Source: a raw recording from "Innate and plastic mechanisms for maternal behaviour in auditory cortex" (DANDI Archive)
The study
Mouse pups away from the nest emit ultrasonic distress calls, and virgin females can learn to retrieve them while co-housed with a mother and litter. The authors imaged excitatory or inhibitory neurons in the auditory cortex of female mice during pure tones, recorded pup calls and calls morphed in tempo, to ask how much sensitivity to calls is innate and how experience and oxytocin shape it.

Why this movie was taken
It belongs to a control series for exposure to calls under the microscope on three consecutive days. The animal is a pup-naive virgin female, never co-housed with pups, on day 2. Calls with changed inter-syllable intervals were played; sound times are not stored. One grey panel shows in vivo two-photon imaging of a calcium indicator (type not recorded) in excitatory neurons; a cell brightens as calcium rises with firing. The clip is a 58.62 s excerpt (230 frames, about 0.26 s apart; raw frames 75-308 of 1220). A 5-frame running mean (1.3 s) and slight smoothing blur fast changes; fine flicker is photon noise. Contrast is fixed; motion and bleaching are uncorrected. Scale is not recorded; the picture may be rotated or mirrored.

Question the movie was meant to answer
Do excitatory neurons in a naive female's auditory cortex change in brightness while tempo-morphed calls are played, and if so which cells, when and how strongly?

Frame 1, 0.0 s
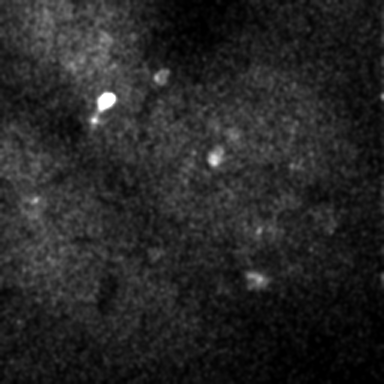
The excitatory neurons of this naive female's auditory cortex are mostly quiet or only dimly labelled, while one cell holds a very strong indicator signal. These neurons receive sound-driven input from the thalamus and from one another, with local inhibition limiting their firing. Spikes open voltage-gated calcium channels, and the calcium that enters binds the indicator. In other work, calcium rises quickly and is cleared over hundreds of milliseconds to seconds, so a bright cell reports recent firing rather than single spikes. The experiment asks whether pup calls with altered syllable spacing recruit these cells before any maternal experience.

The brightest neuron has a pear-shaped soma tapering toward a compact bright spot, which could lie on its own dendrite or be a small part of a neighbouring cell. Its soma saturates the display, so further rises there would be hidden. One frame cannot separate intense firing from heavy indicator expression or a calcium-overloaded, unhealthy cell. A few other somata are faint, one of them ring-like, as expected if the indicator is kept out of the nucleus. The diffuse haze is probably neuropil, the mesh of axons and dendrites, and the darker patches may be vessel shadows or weaker labelling.

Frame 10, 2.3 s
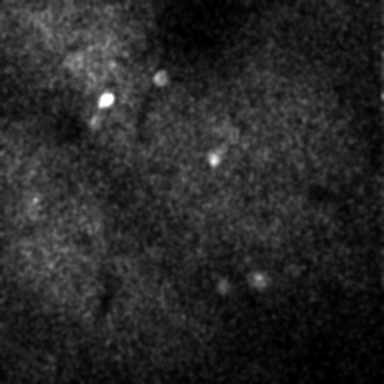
The brightest neuron probably clears calcium after earlier firing. Its saturated area shrinks steadily by about a third over two seconds, as expected when pumps and exchangers outpace entry, although the soma still saturates and its real loss is hidden. The spot beside it dims by about half over the same time. That would fit clearance from a dendrite of this cell, but equally a neighbour's process that had fired earlier.

Other neurons behave separately. A second, fainter neuron emerges beside the lower soma from about 1 s and roughly triples its signal by 2.0 s, a modest calcium rise, while its neighbour loses about a quarter of its brightness. The ring-like cell holds steady and the central neuron dims slightly. The neuropil and vessel shadows keep their pattern, with sideways drift far smaller than a soma, so these opposite changes are better explained by separate calcium levels than by a new depth. Without sound times, none can be called a response to the calls.

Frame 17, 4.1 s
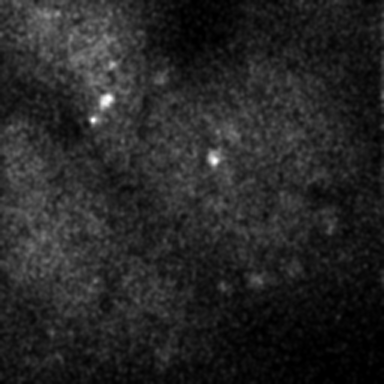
The brightest neuron keeps losing calcium while small structures beside it gain some, so the two compartments are probably not driven by the same spikes. Its soma loses a quarter of its signal between 2.3 and 4.1 s and leaves saturation almost completely. The spot at its tapered end reverses, doubling within about one second to a peak near 3.6 s. Local synaptic input to a dendrite could do this, but a process belonging to another active neuron explains it as well. Two more compact spots on the far side of the soma brighten at nearly the same time, near 3.3 and 3.6 s, which suggests brief activity shared by several fine processes there.

The ring-like cell falls to well under half its brightness between 2.3 and 4.1 s, and the lower pair also dim, as clearance after earlier firing would produce. The central neuron holds steady. The neuropil and vessel pattern is unchanged, so a depth shift is not needed, although one small enough to affect only fine processes cannot be ruled out.

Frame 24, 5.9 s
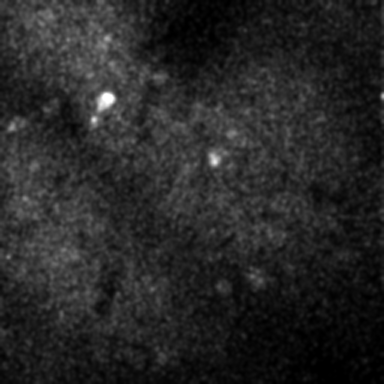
The brightest neuron fires again, and at least two distant cells rise with it. Its soma keeps dimming until about 5.1 s, then climbs back to saturation within less than a second, between 5.6 and 6 s. That is as abrupt as the 1.3 s averaging allows, and it restores the same pear shape in the same place, as calcium entry during a burst would. A neuron across the dark band, faint from about 4.5 s, brightens steeply at the same moment, and a cell cut off by the opposite edge of the field does too.

These three cells are spread across the field, while the central neuron, the lower pair and the neuropil pattern between them hardly change. A change of depth would have to pick out those cells alone, so a small group firing together through shared input is more likely. The spot at the tapered end drifts slightly down as its supposed soma surges, which weakens the idea that it is that neuron's dendrite. Without sound times, the shared rise may be spontaneous or evoked by a call.

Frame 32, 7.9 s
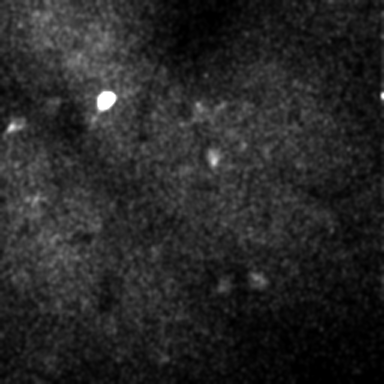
The brightest neuron probably keeps firing, because its calcium stays high instead of being cleared. Its saturated area spreads over the whole soma, mostly by 6.7 s, and is still at its largest at 7.9 s; a single burst would be expected to be fading by then. The neuron across the dark band doubles its signal over the same two seconds, and the cell at the opposite edge does likewise. The group that rose together near 5.8 s therefore stays active together, which suggests a shared drive lasting seconds.

The spot at the tapered end of the brightest neuron peaks briefly near 6.4 s, then falls to less than half by 7.9 s while the soma remains saturated. Calcium in a proximal dendrite usually follows somatic firing, so this spot probably belongs to another cell's process. The central neuron dims slightly and the lower pair strengthen modestly, so the recruitment is confined to a few cells. It cannot be tied to a call.

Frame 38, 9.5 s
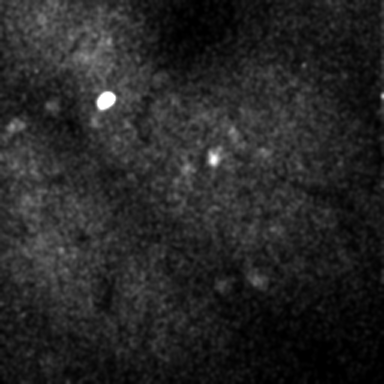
The group that fired together begins to recover, while the central neuron gains calcium on its own. The neuron across the dark band peaks at about 8.2 s and loses nearly half its signal by 9.5 s, and the cell at the opposite edge falls similarly, as pumps and exchangers would bring about once firing slows. The brightest neuron remains saturated but its saturated area shrinks slightly, so its own decline has probably begun unseen.

The central soma dims slightly until 8.4 s, then brightens by about half to 9.5 s, as renewed firing would produce when calcium enters faster than it is cleared. Faint structures beside it also strengthen, perhaps processes of this cell or neighbours sharing its input. A faint cell near the dark band peaks near 9.0 s. Rises and falls overlap in different cells without any change in the neuropil pattern, which suits staggered firing better than a new focal plane. Without sound times, none is an identifiable call response.

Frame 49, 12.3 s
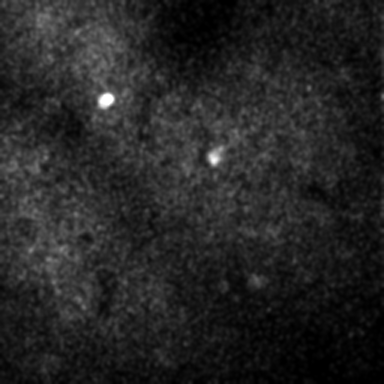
The brightest neuron is clearing calcium slowly after its long active spell. Its saturated soma contracts throughout, without moving, and its lower end is below saturation by 12.3 s. The neuron across the dark band has almost returned to its resting level by then, and the cell at the opposite edge has lost much of its signal after a brief second rise near 10.8 s. Cells that rose together thus recover at different rates; the brightest neuron probably took on more calcium or went on firing longer.

The central neuron stays bright and gains a compact side spot, which rises from about 9 s to a peak near 10.5 s and then falls to about two-thirds. Its soma changes little meanwhile, so the spot is a separate structure with its own calcium rise, either a dendrite or an adjoining small cell. The lower pair dim gradually. The neuropil pattern is unchanged, and the faint dark gaps within it are too variable against photon noise to report depth. No call response can be identified.

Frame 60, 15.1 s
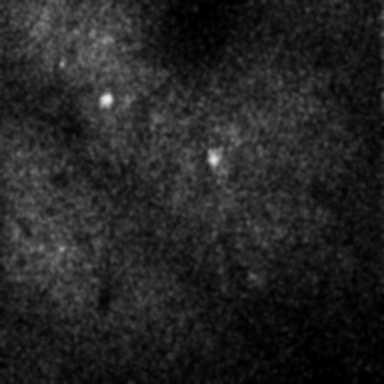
The brightest neuron continues to recover, losing about a third of its remaining signal between 12.3 and 15.1 s and leaving saturation by the end. Its soma stays in place and fades smoothly. The whole decline has now lasted some five seconds, longer than clearance after a single short burst would be expected to take, so firing has probably been tapering off rather than stopping at once. The notched edge of the dimmer soma may be a nucleus or a patch of weaker signal that saturation had hidden.

Elsewhere the changes are small and separate. A faint ring-shaped cell near the dark band, its nucleus probably free of indicator, has a weak rise near 13 s and fades, while a compact spot farther off, perhaps a dendrite, strengthens from about 13 s. The central soma dims by about a fifth by 15.1 s and its side spot fades, as another small spot on its opposite side briefly brightens. No neuron shows a clear calcium rise attributable to calls.

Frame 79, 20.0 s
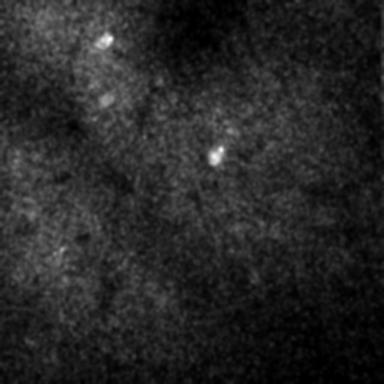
A neuron beyond the formerly brightest one fires a burst. It is not distinguishable at 17.4 s, starts to brighten at about 18.2 s, and peaks near 19.5 s at several times its starting level. Most of that rise takes about one second, near the limit set by the averaging, as rapid calcium entry would produce. It has already begun to fall by 20.0 s.

The formerly brightest soma goes on losing calcium and by 20.0 s holds less than half of its 15.1 s signal, fading in place as it should if firing has nearly stopped. The central neuron brightens by almost half from 15.1 s to about 19 s, and its side spot climbs separately from 18 s, so firing there may overlap with the new burst. A small spot near the dark band peaks at 16.4 s and is gone by 20 s. The diffuse neuropil also becomes slightly brighter across most of the field by 20 s, which might reflect more synaptic input or simply more collected light. None of these changes can be tied to a call.

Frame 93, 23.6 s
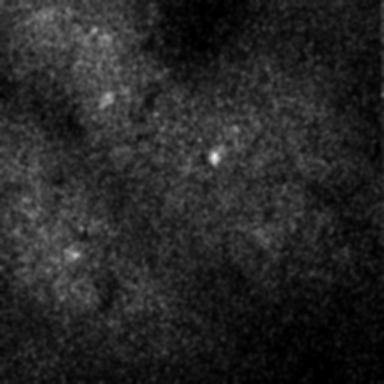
The neuron that fired in the last interval clears its calcium. It lost half its rise within about one second of its 19.5 s peak and is close to background by 22.3 s, a fast rise and slower fall typical of a short burst. The grains left over its soma at 23 s are near the noise and need not be a different slice.

Other cells have brief, separate rises. A small spot between this neuron and the formerly brightest one peaks at 20.7 s and is gone within two seconds, and the neuron by the darkest patch shows a weak rise centred on 21.5 s. The central neuron's side spot falls by more than half from 20.5 s, and its soma dims by over a third to 22.3 s before partly recovering by 23.6 s. A neuron in the neuropil across the dark band starts to brighten from about 22 s and is clear at 23.6 s, roughly as the central soma recovers. The formerly brightest soma stays faint but in place. The onsets are staggered and no call response can be identified.

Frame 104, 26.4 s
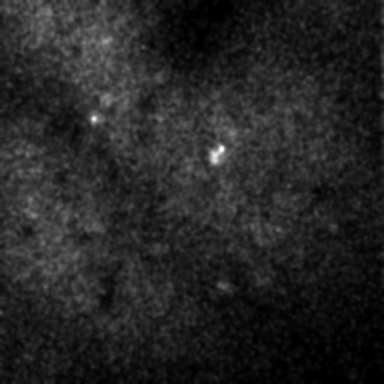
Two small processes gain calcium together while the somata beside them do not. The compact spot near the faint soma by the dark band rises from background to full brightness between about 25.6 and 26.4 s, and the central neuron's side spot more than triples over the same second. The faint soma stays dim and the central soma changes little, so neither rise follows a burst in the neighbouring cell body. Dendrites or axons of other neurons driven by a common input would behave this way. A small step in depth that sharpened both is possible, but the neuropil pattern does not change with it.

Before this, the neuron across the dark band peaks near 23.8 s and fades to about a third by 26.4 s, a course expected for calcium clearance after a short burst. One of the lower cells gains signal gradually and is clearest at 26.4 s. Since these cells move in opposite directions, the shared event seems limited to fine processes, and it cannot be tied to a call.

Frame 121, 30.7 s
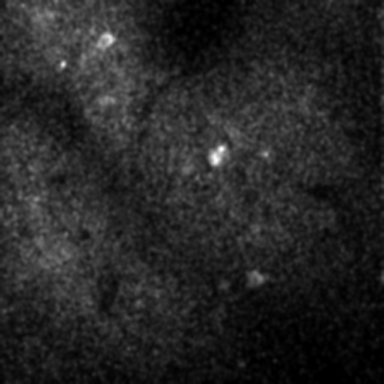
A ring-shaped neuron beside the dark band fires. It is indistinct at 29.9 s, starts to rise at about 30.5 s and is bright by 30.7 s, as rapid calcium entry would produce. It lies where a neuron fired near 19.5 s, so this is probably the same cell on its second burst. Its dim centre fits a nucleus that holds little indicator or has not yet received the calcium wave.

The compact spot near the faint soma by the dark band peaks at 26.6 s and loses half its signal in a little over two seconds, the slow fall expected of calcium clearance. A second spot farther along rises from about 27 s to a peak near 29.4 s. Both are visible at 28.7 s, so they are separate processes, not one that moved. A lower cell gains calcium gradually from about 28 s, while the central neuron and its side spot stay high and nearly constant. The neuropil also brightens by several percent in separate regions near 29 s, perhaps from shared synaptic input or collected light. None of these rises can be tied to a call.

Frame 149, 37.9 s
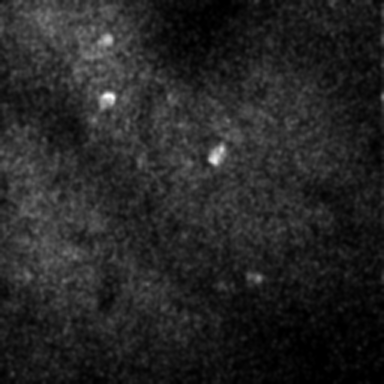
The ring-shaped neuron gives one of the clearest examples of real firing. It reaches saturation by 31.7 s, about a second after onset, and thin processes leaving its soma brighten with it, as calcium carried into the dendrites by back-propagating spikes would do. Its dim centre fills as it peaks. In hippocampal neurons somatic calcium crosses into the nucleus (PMC1950097), which could explain this if some indicator is nuclear, though bright cytoplasm above and below would look similar. The cell falls by about a third by 33.5 s, rises again to a second peak near 34.8 s, then declines to under half of that by 37.9 s: two bursts, each followed by partial clearance.

The soma near the dark band, faint but in place until 36.6 s and probably the formerly brightest neuron, then fires too. It starts to rise at about 37.1 s and is bright by 37.9 s, while the central soma dims only slightly. Its bright cap is probably cytoplasm beside the nucleus. The two neurons do not fire together, and neither can be tied to a call.

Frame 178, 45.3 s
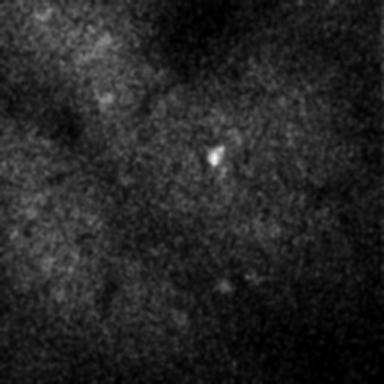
The soma near the dark band clears calcium after a brief burst. It peaks near 38.4 s, loses half its rise in about 1.3 s, and stays faint but in place to 45.3 s. A fast rise with a slower fall suits pumps and exchangers restoring resting calcium, and the central neuron stays bright meanwhile, so the loss is local to this cell. The compact spot at its tapered end stays low through the burst, which again suggests that the spot belongs to another neuron.

Smaller rises cluster afterwards. The central neuron's side spot and the compact spot by the dark band both rise near 41 s, together again as at 26 s. Then the neuron beyond the dark-band soma, a lower cell and a cell across the dark band all begin rising between about 41 and 42 s and peak near 43 to 43.5 s, before falling. Several cells active within one second may share input, though the rises are weak and their onsets are not identical. The lower cell that was bright at 37.9 s fades gradually. None of these changes can be tied to a call.

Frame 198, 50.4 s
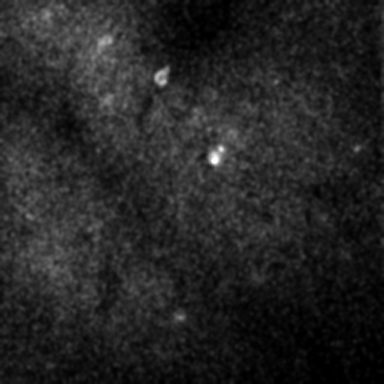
The neuron at the margin of the darkest patch fires. A faint outline is just discernible at 49.7 s, and from about 49.9 s it brightens steeply to a bright ring tapering to one side by 50.4 s. Rapid calcium entry would brighten it this abruptly. It lies where a ring-like cell was bright at the start of the movie, so it is probably that cell firing again after a long quiet period. The dark centre fits a nucleus with little indicator, and the taper is probably the base of a dendrite.

Earlier, a lower cell and the neuron beyond the dark-band soma both peak near 47.4 s, at the same time as a weak rise in the neuron across the dark band, and all have fallen again by 49.7 s. The central neuron's side spot peaks shortly after, near 48.1 s, dips, and returns by 50.4 s. Brief rises in several cells near 47.4 s could reflect shared input, but they are modest and no similar rise accompanies the strong event by the darkest patch. None can be tied to a call.

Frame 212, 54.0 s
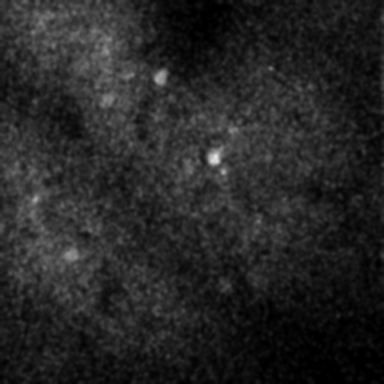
The neuron by the darkest patch completes a calcium transient. It peaks near 50.9 s, about a second after onset, and loses roughly half its signal over the next three seconds, as clearance after a burst would produce. Its dark centre fills as it peaks and stays filled while it fades in place. Calcium reaching indicator in the nucleus a little later than the cytoplasm could cause this, as could a slight movement too small to show in the surrounding neuropil.

A neuron across the dark band fires next. It is barely visible at 51.7 s, is a compact bright soma by 53.0 s, and has lost over a third of its signal by 54.0 s, again a fast rise and slower fall. The central soma dims by almost a third to 53.2 s and starts to recover, while a small spot on the side opposite its usual companion brightens from about 52 s, probably a different process with its own calcium rise. The two strong somatic transients are two seconds apart, so they show no shared recruitment, and neither can be tied to a call.

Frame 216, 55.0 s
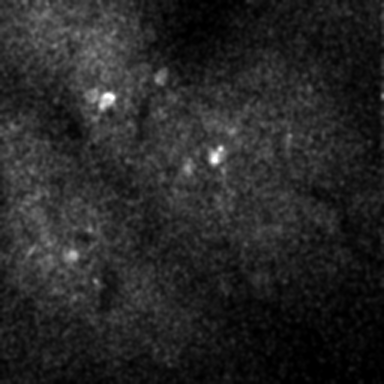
The soma beside the dark band, probably the one that flared at 37.9 s, fires again, and other cells start to rise with it. It is faint but in place through 54.5 s, strengthens by 54.8 s and is saturated along one edge by 55.0 s, as calcium entering during a burst would produce. The bright cap over a dimmer body is probably cytoplasm around an indicator-poor nucleus, and its return in the same place suggests the same cell filling in the same way.

A ring-shaped neighbour emerges beside it from 54.8 s, the central neuron's side spot more than doubles, the neuron across the dark band that fired at 53 s rises again, and cells at two opposite edges of the field begin to brighten. The cell by the darkest patch goes on clearing calcium and the faint spot opposite the central neuron's companion fades. So many onsets within half a second could come from shared input. A sudden depth shift is less likely, because the neuropil and vessel pattern does not change. The rise cannot be tied to a call.

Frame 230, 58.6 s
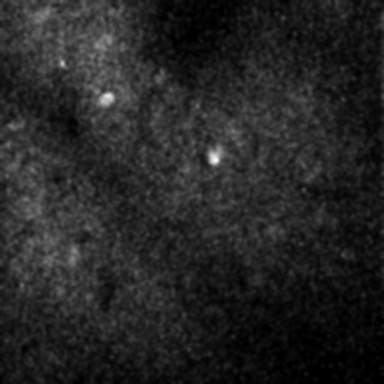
Several neurons finish a shared transient and clear their calcium. The soma beside the dark band fills to a saturated pear shape by 55.5 s, much like the brightest neuron early in the movie, peaks near 56 s, then falls by about half to 58.6 s. A neuron at the near edge across the dark band appears by 55.5 s, peaks at the same moment and loses more than half by 58.6 s, and a cell cut off by the opposite edge peaks near 55.5 s. The same three cells rose together near 5.8 s, so they are probably a small group that receives common input or drives one another. A second neuron across the dark band and the central neuron's side spot also peak near 55.8 s.

The fast rise and slower fall suit a burst followed by pumps and exchangers restoring resting calcium. The ring-shaped neighbour is brightest near 55.5 s and gone by 56.8 s, while a separate compact spot gains signal from about 57.3 s. The central soma stays bright. The shared event could be spontaneous or evoked: without sound times, this excerpt establishes no call response.

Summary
Excitatory neurons in auditory cortex fire when sound-driven and recurrent input outweighs local inhibition. Spikes admit calcium, which brightens the indicator until pumps and exchangers clear it. In this naive female, activity is sparse. Most clear events rise within about a second, as fast as the averaging allows, and lose half their height over one to five seconds, the shape expected of bursts and clearance. One neuron near the dark band dominates: it is saturated at 0.0 s, dims to about 5.1 s, saturates again near 6 s, declines slowly to about 20 s, and fires again near 38 and 55–56 s. A neuron beyond it fires near 19.5, 31.7 and 34.8 s, and the cell by the darkest patch is bright at the start and again at 50.9 s. The central neuron stays bright throughout.

The fine pattern of neuropil and vessel shadows stays constant across the excerpt and sideways drift is far smaller than a soma, so changing calcium is the better explanation for the large swings. Small shifts could still affect faint spots and outlines.

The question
The movie answers this partly. Excitatory neurons do change brightness. The dominant neuron changes most, from saturation (0.0, 8 and 56 s) to barely above neuropil (about 30–36 s). About half a dozen others show clear transients, while the central soma changes more modestly. Most events are staggered, and the number of cells rising together is not clearly above chance. One exception is a small group, the dominant neuron and cells at two opposite edges of the field, which rises together near 5.8 and 55 s. Saturation hides the largest peaks. Whether calls caused any of this is not answered: sound times are missing and one excerpt cannot show tuning to tempo. Spontaneous firing would explain the transients equally well.

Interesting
1. The dominant neuron has active spells lasting seconds, the first declining over some ten seconds, then long quiet periods. In another recording of the same field that day it is mostly dim with brief rises, which argues against permanent calcium overload. Sustained bursting is more likely, though unusual excitability remains possible. I am fairly confident that calcium drives the swings. Targeted electrical recording, with a calcium-insensitive reference label to follow depth, would test it.

2. The dominant neuron and the two cells at opposite edges of the field rise within about half a second of one another twice. They could share input or belong to one recurrent group, and correlated groups are known from spontaneous activity in mouse auditory cortex (PMC6968873). Confidence is moderate that they fire together and low that calls drive them. Correlations across the full recording, aligned to sound times, would test it.

3. Compact spots beside the dominant and central somata brighten together near 26 and 41 s while the dominant soma stays faint, and the dominant soma fires near 38 and 55 s with little change in its spot. In cortical layer 5 cells, transients in the soma and proximal trunk are usually strongly coupled (PMC6974354), so these spots probably belong to other neurons' processes, though local dendritic calcium entry is possible. Imaging at several depths with a structural label would trace each process to its soma.

